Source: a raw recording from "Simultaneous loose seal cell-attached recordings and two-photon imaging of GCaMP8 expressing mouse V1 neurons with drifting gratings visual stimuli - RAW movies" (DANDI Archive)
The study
Layer 2/3 neurons of mouse primary visual cortex express a calcium sensor from an AAV (synapsin promoter). In lightly anaesthetised mice, cell bodies and neuropil are imaged while a loose-seal pipette records one neuron's action potentials and full-field gratings drift before the opposite eye.

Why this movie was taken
It is one of many paired recordings collected to test the sensors. This one uses jGCaMP8f (brighter as calcium rises with firing), mouse 478349, about 135 µm deep. Top: fluorescence; bottom: dF/F against each pixel's 25th percentile in the clip, -13.6% (black) to +93.1% (white). The pipette-recorded putative pyramidal neuron is at about 18% from the left and 55% from the top of each panel. Pixels 0.42 µm. Acquired at 122 Hz, 20 raw frames averaged per frame (about 0.16 s), so faster changes are blurred; an excerpt, 0-32.8 s. Smoothed; no motion or bleaching correction, so shifts of the tissue can also appear in dF/F. Gratings (1 Hz): 225° 1.8-3.8 s, 90° 5.8-7.8, 270° 9.8-11.8, 315° 13.8-15.8 and 17.8-19.8, 180° 21.8-23.8, 135° 25.8-27.8, 225° 29.8-31.8.

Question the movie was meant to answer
How quickly and reliably does the sensor's fluorescence report action potentials in the recorded neuron?

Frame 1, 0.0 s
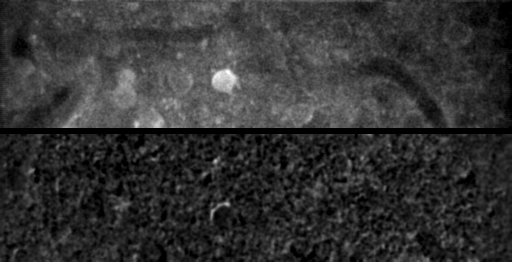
This is upper layer 2/3 of mouse visual cortex, where neuron cell bodies sit in a felt of dendrites and axons and blood vessels cross as dark, sensor-free bands. Each action potential opens voltage-gated calcium channels; the calcium that enters binds jGCaMP8f in the cytoplasm and brightens it, until buffers and pumps clear the calcium. Several neurons appear as rings because the sensor is largely kept out of the nucleus. One very bright cell near the middle is filled throughout, probably from heavy expression with sensor in its nucleus, so its brightness need not mean firing.

Drifting gratings will drive orientation- and direction-tuned neurons, and the pipette on the dim putative pyramidal neuron at the left tests how faithfully its fluorescence follows its spikes. At 0.16 s per frame, the movie can show which cells respond but cannot resolve the sensor's millisecond-scale rise.

No grating is on yet, and the network looks quiet: dF/F is mostly noise, with no clear somatic transient in the recorded neuron. A weak patch at the paired cell bodies just beyond it could be slight spontaneous activity. The thin crescent on the bright cell's edge is better explained by tissue displacement than by calcium.

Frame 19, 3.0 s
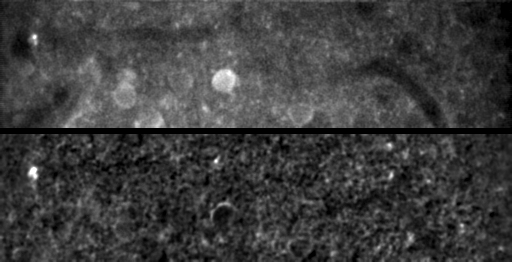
Neurons are already firing before the first grating, and the 225° grating (on at 1.8 s) then adds activity in small processes. At 0.7 to 0.8 s the lower of the paired cells beyond the recorded neuron lights up, rim first and then its centre, and is back at rest by about 1.3 s: a brief spontaneous burst whose calcium appears in the cytoplasm before the nucleus.

The pipette logs four spikes from the recorded neuron at 1.7 s, two at 2.2 s and three at 2.8 s. Its faint soma follows within about one frame, rising by about 18% at 1.8 s and peaking at a similar level at 3.0 s. The first burst precedes the grating, so the later ones need not be visual.

A compact two-lobed structure at the far left, barely visible until 2.5 s, reaches the top of the dF/F range by 3.0 s, probably a piece of dendrite or a pair of boutons. A spot below the bright cell is lit from 2.0 s and one above it strengthens from 2.3 s, while the neuropil rises in two steps. These are plausibly visually driven, though one grating cannot prove it. The bright cell's persistent crescent fits displacement.

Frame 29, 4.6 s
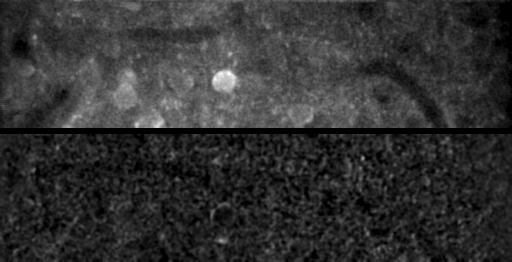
The visually driven activity subsides over this interval, mostly around the end of the grating at 3.8 s. Several small processes on the right and one above the bright cell stay elevated through 3.8 s, then drop sharply by 4.1 to 4.3 s. The spot below the bright cell on its recorded-neuron side, lit since 2.0 s, also fades between 3.9 and 4.1 s, and the diffuse neuropil signal falls. This supports stimulus-driven boutons or dendrites at fixed sites.

The two-lobed structure behaves differently. It loses most of its signal by 3.4 s, while the grating is still on, leaving a weak remnant. This suggests a brief burst of input or spikes followed by rapid clearance, helped by a small process's high surface-to-volume ratio.

The lower paired neuron fires moderately through the second half of the grating: its soma is filled and roughly 30% above its resting level at 3.1 to 3.6 s, then brightens again as a ring at 4.4 s, in the blank. The recorded neuron loses about three quarters of its 3.0 s signal by 3.3 s, as expected when its three spikes at 2.8 s are followed by silence. A second spot, directly below the bright cell and raised since about 2.6 s, is still visible at 4.6 s; displacement of the bright cell may contribute.

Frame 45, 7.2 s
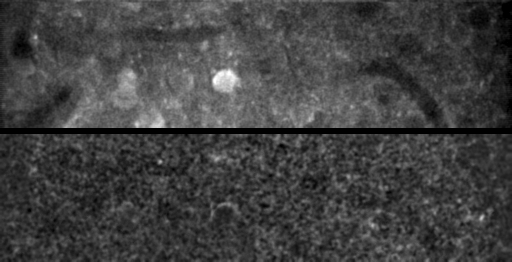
Cortex stays near baseline through the gap between gratings and the first second of the 90° grating (on at 5.8 s), then becomes diffusely active by 7.2 s. The rise comes within one frame, spans much of the neuropil, is strongest on the right, and carries a few bright puncta beyond the curved vessel and one at the upper left. This suggests many fine axons and dendrites loading calcium together. The late start argues against a simple onset response; stimulus timing within the 1 Hz drift, or a slow network up-state under light anaesthesia, could explain it, but one frame cannot separate these.

The spot directly below the bright cell has faded by 5.1 s. The two-lobed structure is quiet until a weak glow at 7.2 s, within the general rise, so its strong response to 225° could reflect direction preference or chance.

The recorded neuron is silent on the pipette and shows no transient. Its lower paired neighbour sinks to its dimmest state by 6.7 s while nearby outlines hold, so it has probably stopped firing rather than moved out of focus.

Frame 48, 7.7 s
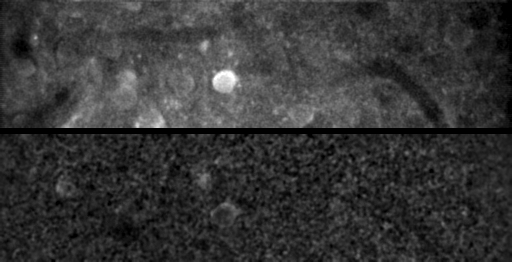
A second cell body now shows a clear somatic calcium transient. Near the end of the 90° grating, a neuron at the left, up and outward from the recorded cell, lights up as a ring at 7.4 s, peaks near 7.5 s and is fading by 7.7 s. The ring fits calcium in cytoplasm around a sensor-poor nucleus, probably from a short burst of spikes. Other cell bodies also sharpen, suggesting a focal shift, but they stay sharp as this ring fades, which favours calcium.

Almost together, a small elongated structure between the bright cell and the upper vessel flares at 7.5 s, with a weaker halo, then halves by 7.7 s. It was silent during the first grating. The separate site further above the bright cell, active then, also brightens modestly at 7.4 s, so that one may be more broadly tuned, though chance is possible.

The diffuse neuropil signal falls before the grating ends at 7.8 s, so that rise was a brief population event. The recorded neuron fires one spike at 7.5 s by the pipette, with a somatic rise too small to pick out by eye. Its lower paired neighbour returns to its dim resting level.

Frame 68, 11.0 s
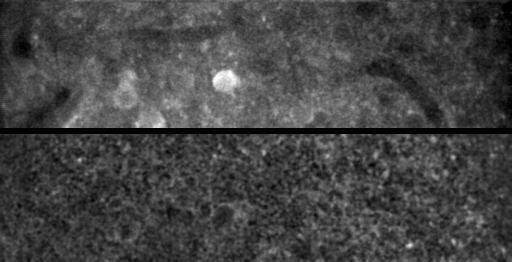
Cortex falls quiet after the 90° grating, but not for long: a second diffuse neuropil rise comes at 8.4 to 8.7 s with no grating on screen. Bright puncta flash with it at the upper left, and a string of puncta at the far right is lit from 8.7 to 9.0 s, probably boutons along one axon. This population event must be internally generated, so the network can produce such rises by itself.

Two cell bodies follow. The lower paired neuron, at rest until 9.0 s, becomes a ring at 9.3 s and fades by about 9.8 s; a neuron at the lower edge, nearer the middle of the field, brightens at 9.3 s, peaks at 9.5 s and drops by 9.7 s. Their different time courses favour brief spike bursts over a shared focal shift. The recorded neuron fires one spike at 9.9 s by the pipette with no visible transient.

During the 270° grating (on at 9.8 s), the outward neuron that fired at 7.5 s forms a ring again at 10.7 s. Neuropil then rises from 10.8 s and by 11.0 s is broadly active, most on the right, with bright puncta. Visual drive is likely, but the event in the blank means a chance up-state cannot be excluded.

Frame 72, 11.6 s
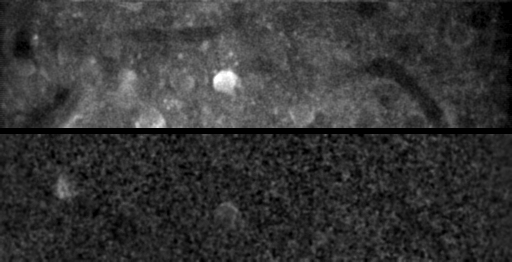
The outward neuron fires again as the diffuse neuropil activity fades. Its soma is indistinct in dF/F from 11.0 to 11.3 s, lights up abruptly at 11.5 s with a thin process, and is more compact and dimmer by 11.6 s. The wedge shape suggests a pyramidal cell with a proximal dendrite, probably invaded by the same spike burst. The process fades first, as expected if its small volume clears calcium faster, though a focal shift could also hide it.

Its centre lies within about 1 µm of the rings at 7.5 and 10.7 s, so this is almost certainly one neuron, responding to this orientation drifting in both directions. Its two bursts in this grating are about 0.8 s apart, close to the 1 Hz drift, so its spikes may follow the bars; two bursts are too few to tell.

Neuropil falls steadily before the grating ends, again a brief population event. The bright cell rises across its whole soma at 11.5 s and is lower by 11.8 s. A sideways shift would only move its edge, so calcium or a small depth shift is involved. The recorded neuron is silent on the pipette and shows no transient.

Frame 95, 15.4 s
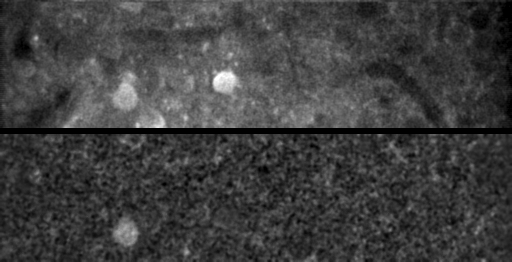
The lower paired neuron mounts the strongest somatic response so far. It rests until 13.6 s, shows a faint ring at 13.8 to 13.9 s, just as the 315° grating comes on, and is a bright ring at 14.1 s whose centre fills by 14.3 s. Cytoplasmic calcium probably rose first under repeated spiking, with some nuclear sensor reporting it slightly later. The signal then swings down and up several times, at 14.6, 14.8, 14.9 and 15.4 s, as expected from successive short bursts. Neighbours barely change, which argues against focus. One trial cannot establish a 315° preference. A short vertical process between this cell and the bright cell flashes at 14.4 to 14.6 s.

Just before the grating, the recorded neuron fires four spikes at 13.1 to 13.4 s by the pipette. Its soma brightens over those frames to a faint ring, about 13% above the preceding level, and fades by 13.8 s. A single spike at 14.1 s leaves no distinct rise. A punctum, a soma on the near side of the curved vessel and a fine process also brighten at 13.0 to 13.4 s as neuropil rises, so these spikes came with a brief spontaneous population event.

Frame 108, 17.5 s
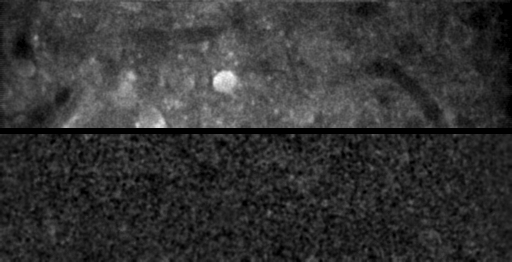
The lower paired neuron adds a stronger burst near the end of the 315° grating, then recovers once the stimulus has gone. Its response jumps between 15.4 and 15.7 s, with a bright rim and a tapered apex that is probably the base of a dendrite loading with calcium too, and peaks at 15.9 s. It remains high at 16.1 s, 0.3 s after the grating ends. By 16.4 s the rim and taper have faded more than the centre, leaving a smaller, filled disc. The disc rises once more at 17.1 s before fading to near rest by 17.5 s.

The centre outlasting the rim supports slow nuclear calcium, while the late rise shows that some spiking continued. jGCaMP8f itself also decays about three times more slowly after a train than after one spike in brain-slice boutons (PMC12045362), so it adds to the tail. Steady neighbours argue against a focal shift.

Neuropil rises briefly around 15.6 s, with a bright process at the lower left. A punctum beside the recorded neuron flashes at 17.2 s, and a faint somatic ring near the curved vessel's lower end at 17.5 s may be spontaneous spiking. The recorded neuron fires one spike at 16.7 s by the pipette, without a distinct transient.

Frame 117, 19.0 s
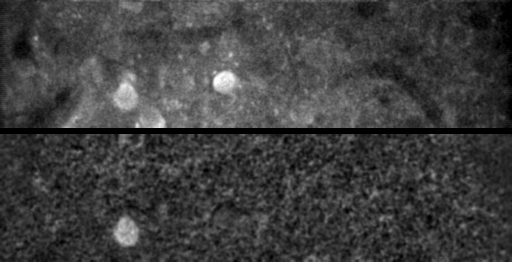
The lower paired neuron responds to a second 315° grating (on at 17.8 s), making visual drive much more likely than a chance burst. Its soma is quiet at 17.7 s, bright by 18.0 s, down to a dim, filled disc from 18.4 to 18.7 s, then bright again with a tapered apex at 19.0 s. The roughly 1 s spacing matches the 1 Hz drift, so its spikes may follow each passing bar, as in simple cells. The first 315° trial was less clearly rhythmic, so this is tentative. The fast fall between bursts fits cytoplasmic clearance, and the dim disc may again be residual nuclear calcium.

The recorded neuron fires one spike at 18.0 s and two at 18.5 s by the pipette. The pair gives a faint somatic ring at 18.5 s, about 7% above the preceding level; the single spike gives a smaller-looking rise of similar size within the general neuropil increase, so neither would be secure from fluorescence alone.

A partial ring on a cell at the upper edge appears with the neuropil increase at 18.0 s and lingers. Its brightness has been creeping up since about 15 s, so slow displacement explains it better than a response. The bright cell's dark upper edge also suggests displacement.

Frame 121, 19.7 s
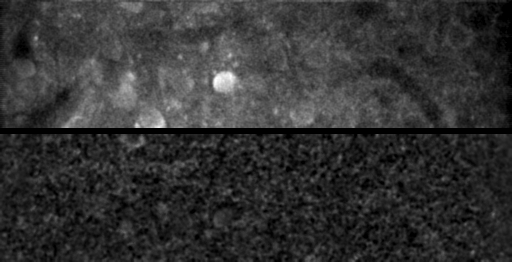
The recorded neuron gives a brief, clear transient 1.4 s into the second 315° grating. The pipette logs two spikes at 19.2 s, and a wedge-shaped soma appears at its position in that frame, about 11% above the preceding level. Just over half of the signal remains at 19.4 s, a third at 19.5 s, and it is near rest by 19.7 s. Two spikes close together are thus enough to mark the soma, and calcium is cleared quickly from the cytoplasm; one frame cannot resolve the rise.

The lower paired neuron ends its second burst: its soma is still bright at 19.2 s, roughly half as strong at 19.4 s, a small faint disc at 19.5 s and nearly gone by 19.7 s, before the grating stops. This supports firing tied to part of each drift cycle. The shorter tail than after the first 315° trial suggests that continued spiking, or a larger calcium load, prolonged that one.

The upper-edge cell keeps the same faint arc throughout, as displacement would produce.

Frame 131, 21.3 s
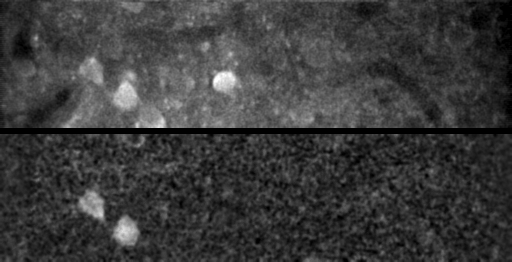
The recorded neuron now mounts its strongest calcium response so far, in the blank after the 315° grating. The pipette logs ten spikes between 20.5 and 21.3 s, and the soma climbs with them: indistinct at 20.5 s, a dim wedge at 20.8 s, brighter at 21.0 s, and a bright, filled soma tapering into a probable dendrite base by 21.3 s, about 40% above its starting level. jGCaMP8f rises in milliseconds, so the half-second climb is set by the spike train, which adds calcium faster than it is cleared, with some apparently reaching the nucleus. Its neighbours hold steady, which argues against a focal shift. With no grating on, the train is spontaneous or after-activity.

The lower paired neuron fires two more bursts without a stimulus: bright at 20.0 to 20.2 s, nearly gone at 20.5 s, then bright from 20.8 s onward. This weakens my reading that its roughly 1 s rhythm follows the drifting bars. Intrinsic bursting, slow network fluctuation or after-activity now seem as likely. Neuropil stays near baseline, so no broad population event is evident, though the two cells may share local input.

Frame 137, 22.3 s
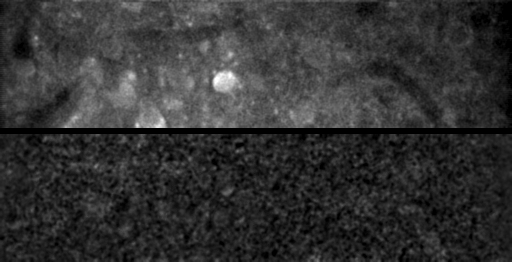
Both bursting neurons recover, the recorded cell first, so their calcium is not strictly synchronous. The recorded soma is already dimmer at 21.5 s, when its lower neighbour peaks. The neighbour then drops sharply by 21.6 s.

Each cell shows a fast fall followed by a slower tail. The recorded neuron loses almost half of its signal by 21.6 s, holds that level to 21.8 s and is close to rest by 22.3 s. The pipette logs one late spike at 21.7 s, so the hold is best explained by a little fresh calcium arriving during the decay. The fast phase fits cytoplasmic extrusion and buffering once the train stops; the rest of the tail could be nuclear calcium, or slow release of calcium from jGCaMP8f, whose decay lengthens about threefold after spike trains in brain-slice boutons (PMC12045362). The neighbour shrinks to a small central disc, again favouring nuclear calcium. Small spots at the recorded cell's margin at 21.5 s may be dendrite bases still loaded with calcium.

The 180° grating starts at 21.8 s, but neither neuron re-brightens by 22.3 s and neuropil stays near baseline. Half a second is too early to call either unresponsive to this direction.

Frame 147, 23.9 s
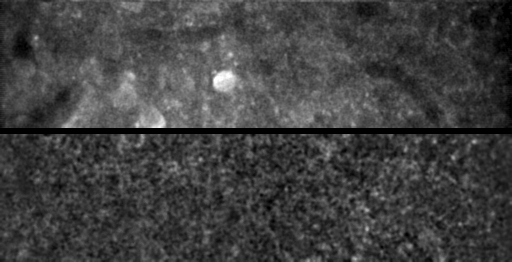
A small neuronal process, rather than a soma, gives the strongest response to the 180° grating. Beside the upper end of the curved vessel, a bright spot with a faint halo appears at 22.6 s, broadens into a patch by 22.8 s and has nearly gone by 23.1 s. This fits calcium entering a short dendritic segment or a cluster of boutons, spreading or recruiting neighbours, then clearing quickly. A punctum along the upper vessel also flashes at 22.8 s. One trial cannot show that either prefers this direction.

The recorded neuron is silent on the pipette throughout this grating and shows no transient. Its lower neighbour gives only a faint, one-frame glow at 23.4 s, so neither responds clearly to 180° here.

Neuropil is near baseline at 23.1 s but rises broadly at 23.9 s, just after the grating ends, with puncta mostly on the right. A few puncta at the far right, apparently the string that flashed in the blank before the 270° grating, are lit just before it, at 23.8 s. An offset response or a slow network up-state both fit, although softened cell outlines suggest that focus contributes.

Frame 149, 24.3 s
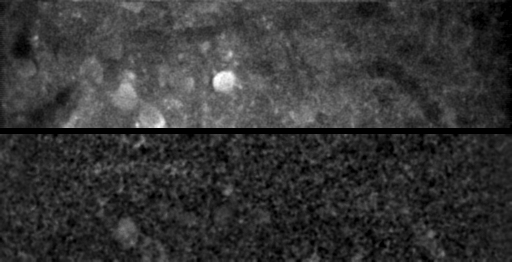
The lower paired neuron fires a brief burst about 0.3 s after the 180° grating ends, just as the diffuse neuropil activity collapses. Its soma is indistinct at 23.9 s, a bright ring with a partly filled centre at 24.1 s, and a dimmer, rimless disc at 24.3 s. This repeats its earlier sequence: fast cytoplasmic calcium from a few spikes, then a weaker residue that is probably nuclear. Other somata barely change as the ring appears, and they sharpen as it fades, so calcium explains the rise and fall better than focus does.

The spikes came with no grating on screen, so they could be an offset response, output driven by the preceding population event, or this cell's own bursting. The neuropil falls from its broad rise to near baseline within about 0.4 s, consistent with brief input shared by many processes.

The recorded neuron becomes more distinct in raw fluorescence but shows no clear dF/F transient, so this is probably refocusing rather than spiking.

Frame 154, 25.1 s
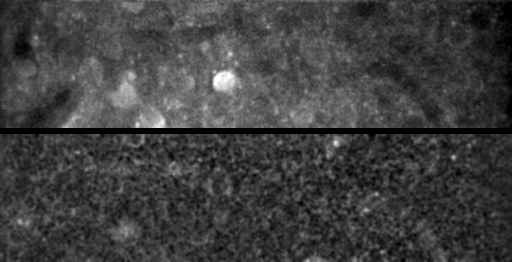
The lower paired neuron keeps firing through the blank after the 180° grating. Its soma is faint at 24.4 s, bright and filled at 24.6 s, little changed at 24.8 s, slightly brighter with a tapered apex at 24.9 s, and still raised but less sharply outlined at 25.1 s. The signal stays well above rest for at least half a second, so ongoing spiking is more likely than separate bursts. With no stimulus on, this further weakens the link to the 1 Hz drift and favours intrinsic bursting or ongoing network input. Sharper neighbours at 24.6 s mean focus may add to that first rise.

Between bursts, at 24.4 s, the rim has lost most of its signal while the centre is still clearly raised. This fits cytoplasmic calcium clearing first and nuclear calcium lingering.

At 24.6 s a faint thread runs above the soma, perhaps its apical dendrite invaded by the same spikes, though it is close to noise.

At 25.1 s a small paired spot at the far left and scattered puncta brighten, probably spontaneous activity in boutons or dendrites. The recorded neuron is silent on the pipette and shows no transient.

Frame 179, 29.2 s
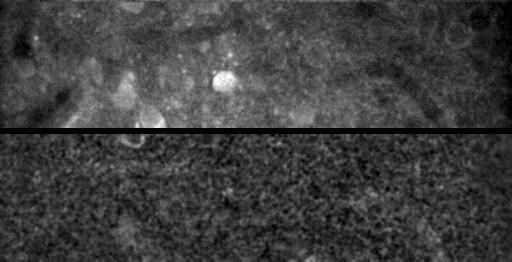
Three neighbouring neurons fire around the start of the 135° grating (on at 25.8 s), and the recorded cell goes first. The pipette logs six spikes from 25.2 to 25.7 s, all before onset, so they are spontaneous. The soma brightens dimly at 25.4 s, then at 25.7 s forms a bright ring tapering toward its paired neighbours, probably a dendrite base. It halves within one frame and leaves a faint, slowly fading tail.

The lower paired neuron is bright and filled from 26.1 to 26.7 s, and the neuron at the lower edge builds from 26.1 s to an intense ring at 26.4 s, its first clear response. Shared visual or local input could drive both, but only weak remnants survive at 27.2 s, mid-grating. The lower paired neuron also fires without stimuli, so 135° tuning is unproven.

A second wave spans the end of the grating (27.8 s), as neuropil rises again. A process at the lower edge is bright from 27.7 to 28.2 s, the two-lobed structure at the far left flares at 28.0 to 28.4 s in the blank, and a neuron beyond the curved vessel flashes as a ring at 28.4 s. An offset response or a network up-state could explain it. By 29.2 s activity is low. The upper-edge arc persists regardless of gratings, as displacement would.

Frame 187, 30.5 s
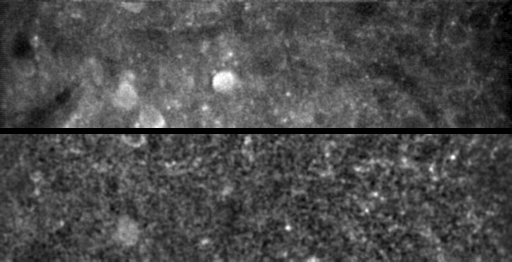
Cortex begins to respond 0.5 to 0.7 s into the second 225° grating (on at 29.8 s), mostly in fine processes. Neuropil is near baseline at 30.0 s; a few puncta rise by 30.3 s, and many more stand out on the right by 30.5 s, probably boutons or dendritic segments loading calcium. The spot below the bright cell on its recorded-neuron side, lit through the first 225° grating and silent in every other one, comes on again at 30.3 s, which makes a visually tuned process likely. The curved vessel blurs at the same time, so some puncta may simply be coming into focus.

The two-lobed structure at the far left flashes at 29.7 s, before onset, and is gone by 30.0 s; it returns only weakly. As it also flared in the preceding blank, spontaneous activity explains it at least as well as direction preference.

The lower paired neuron is active at 29.3 s, is indistinct from 29.7 s, then reappears as a faint disc at 30.3 s and strengthens by 30.5 s, again active with and without a stimulus. The recorded neuron fires one spike at 30.3 s by the pipette; any somatic rise is barely above noise and coincides with the neuropil rise.

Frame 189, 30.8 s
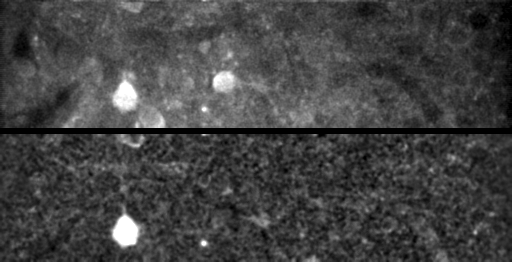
The lower paired neuron produces the largest calcium response of the movie so far, about 1 s into the second 225° grating. Its soma climbs from a dim disc at 30.5 s to a clearly bright one at 30.7 s, then exceeds the top of the dF/F range by 30.8 s, so the true peak is hidden. This accelerating rise probably reflects a lengthening or quickening spike train, with calcium entering faster than it is cleared. A thin thread now rises from the tapered apex, probably an apical dendrite invaded by the same spikes, which strengthens my tentative reading at 24.6 s. The first 225° grating evoked only a faint rise, so direction tuning remains unproven.

The small spot below the bright cell also strengthens throughout, while neuropil and most puncta on the right fade, so activity has become local. Sharper cell and vessel outlines mean refocusing may help reveal fine processes, including the one beside the bright cell. The recorded neuron shows no distinct transient.

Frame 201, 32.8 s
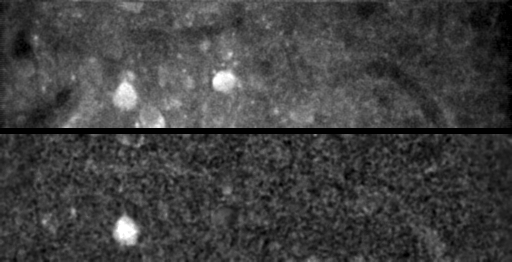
The lower paired neuron stays active through the end of the movie, adding a second large burst after the 225° grating has stopped (31.8 s). Its dF/F falls below saturation by 31.2 s and is lowest at 31.3 s, with the apical thread gone. The soma stays filled, suggesting ongoing spikes or a large calcium load, perhaps partly nuclear, since the centre stays brighter than the rim. It climbs slightly by 31.8 s, saturates again at 32.1 to 32.3 s, dips at 32.6 s and turns up once more in the last frame. A peak after grating offset again favours intrinsic bursting or network input over drift-locked drive.

The small spot below the bright cell stays intense to 31.8 s and has lost most of its signal by 32.0 s. It has now tracked both 225° gratings from shortly after onset to their end and answered no other direction, as expected of a direction-tuned bouton or dendritic segment. A spot beside the bright cell flashes only at 32.0 to 32.1 s, probably a brief bouton or dendrite event. A partial somatic ring toward the curved vessel could be spiking or refocusing.

The pipette logs one spike from the recorded neuron at 31.0 s, and its soma shows no distinct transient, so this single spike goes unreported here.

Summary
In layer 2/3 of visual cortex, spikes open calcium channels; calcium brightens jGCaMP8f in somata and processes until buffering and extrusion lower it again. Neuropil rose diffusely during most gratings (for example about 3.0, 7.2, 11.0, 15.6 and 30.5 s), but also in blanks (8.5, 13.1, 23.9 and 28.2 s), so visual drive and network up-states both contribute. In another mouse shown the same sequence, neuropil followed the gratings more closely. A neuron outward of the recorded cell fired at 7.5, 10.7 and 11.5 s, and two others at 9.5 and 28.4 s.

The recorded neuron fired sparsely, with visible transients at 1.8, 3.0, 13.4, 18.5 and 19.2 s and strong ones at 21.3 and 25.7 s, mostly outside gratings or just before them. Its lower neighbour dominated, firing at 0.7 s, during 315° gratings (14.1-16.1 and 18.0-19.4 s) and in blanks (20.0-21.5 and 24.1-25.1 s), saturating at 30.8 and 32.1 s. The very bright cell's edge changes were mainly displacement, but its whole-soma rises at 11.5 and 12.8 s need calcium or a depth shift.

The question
The pipette's spike times allow a rough score. After subtracting nearby neuropil, all eight groups of two or more spikes gave a rise larger than any in spike-free stretches (about 3%), though the pair at 2.2 s, on an earlier tail, only just did. Of eight isolated single spikes, three did (7.5, 18.0 and 30.3 s), two of them marginally; a ninth, at 21.7 s, appears only as a pause in a decay. Two to four spikes gave about 5-18%, six in 0.5 s and ten in 0.8 s each about 40%. Bursts are therefore reported reliably here and single spikes are not. That limit belongs to this averaged clip and one dim cell, not necessarily to the sensor.

For speed, the soma brightened in the frame of the spikes or the next, so latency is at most about 0.16 s and the true rise is unresolved. After the 2.8, 19.2 and 25.7 s groups, about half the signal remained one frame later and a quarter to a third after two. The climb to 21.3 s reflects ten spikes adding up. The 122 Hz frames are needed for the true rise and single-spike detection.

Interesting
1. The lower paired neuron bursts with and without gratings and ends strongly active. This could be intrinsic bursting, recurrent input, or altered excitability from heavy sensor expression, although synapsin-driven AAV GCaMP6s produced aberrant calcium waves in hippocampus and none in visual or somatosensory cortex (PMC11265795). I am confident of the stimulus-independent activity, not of its cause. Repeated randomised trials, a recording from this cell and synaptic blockers would separate these.

2. In the lower neuron the rim often brightens first (0.7 and 14.1 s) and the centre outlasts it (16.4 and 24.4 s), as expected if nuclear calcium follows the cytoplasm slowly. Confidence is moderate: focus can mimic a filled disc, and jGCaMP8f decay itself slows about threefold after spike trains in brain-slice boutons (PMC12045362), though that alone would not separate centre from rim. Nucleus-targeted and nucleus-excluded sensors with evoked trains would test it.

3. Some responses look tuned. The outward neuron's transients, all at one place, came during 90° and 270°, suggesting orientation tuning without strong direction preference. A small process below the bright cell was lit through both 225° gratings and no others. Confidence is moderate for the process, which repeated, and low for the neuron, tested once per direction; repeated, motion-corrected trials at all directions would test both.

